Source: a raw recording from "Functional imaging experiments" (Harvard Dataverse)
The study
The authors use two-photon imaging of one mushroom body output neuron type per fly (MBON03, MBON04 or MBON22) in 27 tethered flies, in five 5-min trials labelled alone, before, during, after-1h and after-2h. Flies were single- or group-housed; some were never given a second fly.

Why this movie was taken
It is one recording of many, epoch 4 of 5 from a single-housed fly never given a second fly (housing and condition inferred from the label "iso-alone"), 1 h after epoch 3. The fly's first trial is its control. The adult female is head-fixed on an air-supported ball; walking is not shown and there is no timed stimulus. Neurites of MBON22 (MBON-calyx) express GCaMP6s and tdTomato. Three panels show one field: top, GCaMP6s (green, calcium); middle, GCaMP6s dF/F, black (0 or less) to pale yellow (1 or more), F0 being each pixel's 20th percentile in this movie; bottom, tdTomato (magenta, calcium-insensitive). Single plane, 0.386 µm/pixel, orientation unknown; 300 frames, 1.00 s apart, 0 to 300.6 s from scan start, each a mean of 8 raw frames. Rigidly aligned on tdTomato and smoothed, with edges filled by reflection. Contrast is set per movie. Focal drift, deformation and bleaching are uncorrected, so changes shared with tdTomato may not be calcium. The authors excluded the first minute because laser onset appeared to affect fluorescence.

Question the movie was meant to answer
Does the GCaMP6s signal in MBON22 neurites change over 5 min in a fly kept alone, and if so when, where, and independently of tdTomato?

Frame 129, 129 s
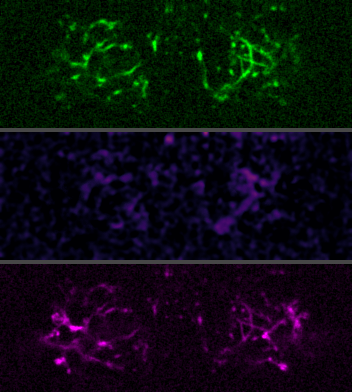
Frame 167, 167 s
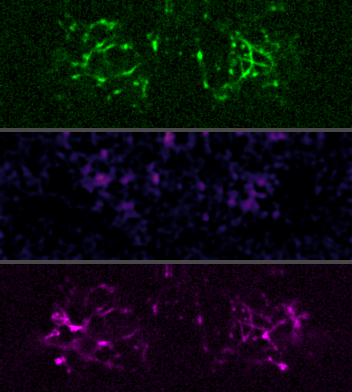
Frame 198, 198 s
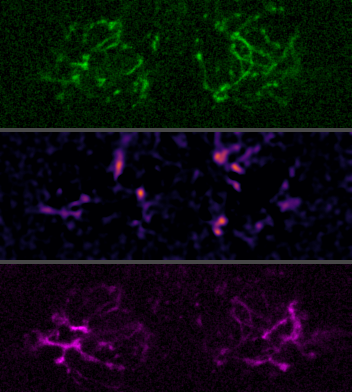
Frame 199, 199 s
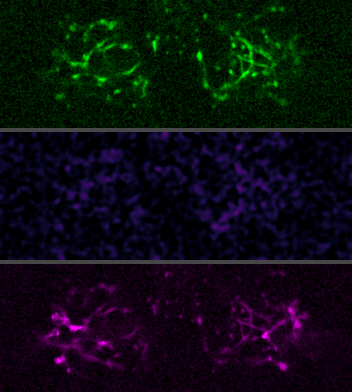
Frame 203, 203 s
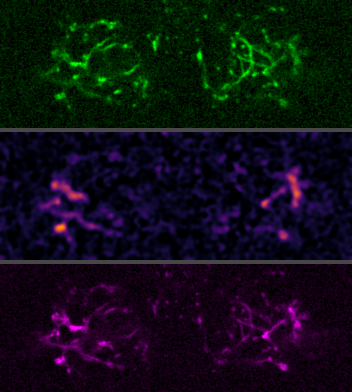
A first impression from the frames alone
Outer neurites lose and regain almost half their GCaMP6s signal while central neurites in the same plane hardly change. Seen: outer dF/F is nearly absent at 112, 129, 146, 167 and 180 s and strong at 203 s, while the tdTomato-filled outer swellings and forks look the same throughout. Central branches stay sharp and bright in GCaMP6s. My notes put the outer ratio to tdTomato at little more than half its 60-80 s level, with the central ratio steady. Bleaching, laser power or whole-field focus should affect both zones. Inference: either one cell type has compartments with separate calcium control (for example local presynaptic modulation), or the driver labels a second cell type in the center. If the second is true, averaging one ROI over an arbor would mix two signals and hide the state change. The background does not mention this division.

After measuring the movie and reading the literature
Lateral branches dim alone, then recover, in fly
In one recording of one fly, labelled as a single memory-output neuron type, the lateral branches on both sides of the brain lost over half their calcium-sensor signal together for about 100 seconds and regained it within seconds while the interwoven central branches did not; whether these are two kinds of cell or two parts of one cell is untested.

What could not be tested comes first. All five movies are from one fly, the deep loss occurred once, and there is no single-cell labelling, walking record or calcium-independent control. Cell identity and cause are therefore open.

The event itself is real and larger than stated. With masks defined from the fly's other recordings, the lateral, tdTomato-rich branches on both sides lose 52-55% of their GCaMP6s/tdTomato ratio between 60-90 s and 125-186 s, reach about 60% loss before 198 s and return within about 7 s. The decline starts near 85-90 s, before the reader's frame 110. tdTomato in the same pixels falls 2-5%. All 8 outer pieces measured fall and all 11 central pieces rise by 9-15%. In small tiles, 60 of 60 low-ratio and 0 of 86 high-ratio tiles fall below 0.75.

Focus is the obvious artefact, and this brain does jump. Yet the structural image around the outer branches is alike in both states (r 0.9966, ceiling 0.9974; true jumps 0.633), and frames matched on structure still give GCaMP 0.45 with tdTomato 0.97. Averaging, alignment or contrast could not dim one set alone, though blur can create intermediate pixels.

The division recurs. In each of five movies 60 of 60 low-ratio tiles follow the outer set rather than the central one, and 67 to 84 of 86 high-ratio tiles do the reverse. Outer left and right move together (detrended r 0.92-0.98), without the central set (-0.09 to 0.10). A loss this deep is in 1 of 5 movies.

Some results limit the claim. Three ratio groups fit better than two, although mixing two sources predicts the intermediate tiles (r 0.93). Outer and central share a trend in epoch 1 (r 0.38). Central fluctuations follow tdTomato (r 0.45-0.77), so I do not claim a separate calcium rhythm there. In the four other movies structure explains 8-36% of outer green variance.

I infer two interwoven labelled cell kinds (about 60%), partly from a step in ratio and response within about 2 um; compartments of one neuron remain possible (about 27%). MB-CP1, the published MBON22, has bilateral terminals, so bilateral synchrony is not itself new. Recovery began at one brain displacement, but motion-triggered averages show no rule.

The practical point is that one ROI over both sets shows only a 7% fall. The record mentions no such division; the source paper was not found. Local calcium is known in APL. What is left as new is the selective, reversible loss in an MBON22-labelled fly.

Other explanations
1. One neuron type with separately controlled calcium compartments (ipsilateral/contralateral branches, shaft/terminals): about 27%. For: PMC4273437 reports bilateral crepine terminals for each MB-CP1, so mirror-image compartments are possible; branches abut; low resting calcium also lowers the ratio; intermediates exist. Against: step within about 2 um, intermediates predicted by mixing. Needs single-cell labelling.
2. Focus or plane change: about 4% for the E4 loss (r 0.9966 vs 0.633; matched frames 0.45; red and template match explain 2% of outer green variance). They explain 8-36% in the other four movies and much of the central fluctuation, so small excursions there are less secure.
3. Bleaching, laser power or detector gain: about 1%; central green does not fall and the outer signal returns in seconds.
4. Non-calcium effect on GCaMP in one set (for example pH): about 6%; no test possible here.
5. Other: about 2%.
Cause of recovery, untested: it began at one brain displacement (about frames 196-198). Motion-triggered averages give no rule: outer p = 0.14-0.77 in 5 of 5 movies; one of five central tests p = 0.006, uncorrected.

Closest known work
Nearest by kind: PMC7541083 (opened in part), localized activity inside one mushroom body neuron, APL. Same: decoupled calcium in one neuron. Differs: another neuron, local stimulation, attenuation over tens to hundreds of um rather than about 2 um.
Nearest by cell: PMC4273437 (opened in part), MBON-calyx/MB-CP1 (MBON-22): one cell per hemisphere, drivers MB622B and MB242A, dendrites in calyx, pedunculus and lateral horn, terminals bilaterally in the crepine. Makes bilateral synchrony ordinary; the passages seen are anatomy, with no activity and no two sets.
PMC10168698 (opened in part): brain-wide activity change with walking; candidate cause only.
PMC4273436 (opened in part): MB242A drives MBON-calyx; sleep screen; no calcium of this type in passages seen.
PMC7909955 (opened in part): only neuPrint mentions of MBON22.
PMC10945696 (opened, no match for MBON22, calyx or MB242A).
PMC10225628 (abstract only): larval calyx output neurons, odor responses.
Left as new: an unstimulated, bilaterally synchronous GCaMP loss and return limited to one of two neurite sets in an MBON22-labelled recording, in one fly.

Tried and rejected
For the E4 loss: focus change (template, matched frames, regression), bleaching, gain and saturation rejected.
Could processing make it? No projection is used; 8-frame averaging, smoothing, rigid alignment and fixed per-movie contrast cannot lower one set for 100 s with its tdTomato unchanged, and arbors lie away from reflected edges. Smoothing and optical blur can create intermediate pixels, consistent with mixing. The exact percentage depends on background subtraction and inverted display gamma; red bleed-through would make the true loss larger; raw data were not available.
Narrowed: 'outer zone versus central zone'. A swelling inside left central territory (104,79) has intermediate ratio 0.90, keeps 0.78 and has a fitted outer share of 0.38, so position alone is not the rule; it could be overlap.
Withdrawn: independent calcium rhythm in the central set (shared with red). Not supported: movement-triggered recovery as a rule. Unlikely: left cell versus right cell, as the pattern is mirror-symmetric.
Untested inference: arbors only about 64 um apart at the stated scale suit crepine better than calyx.

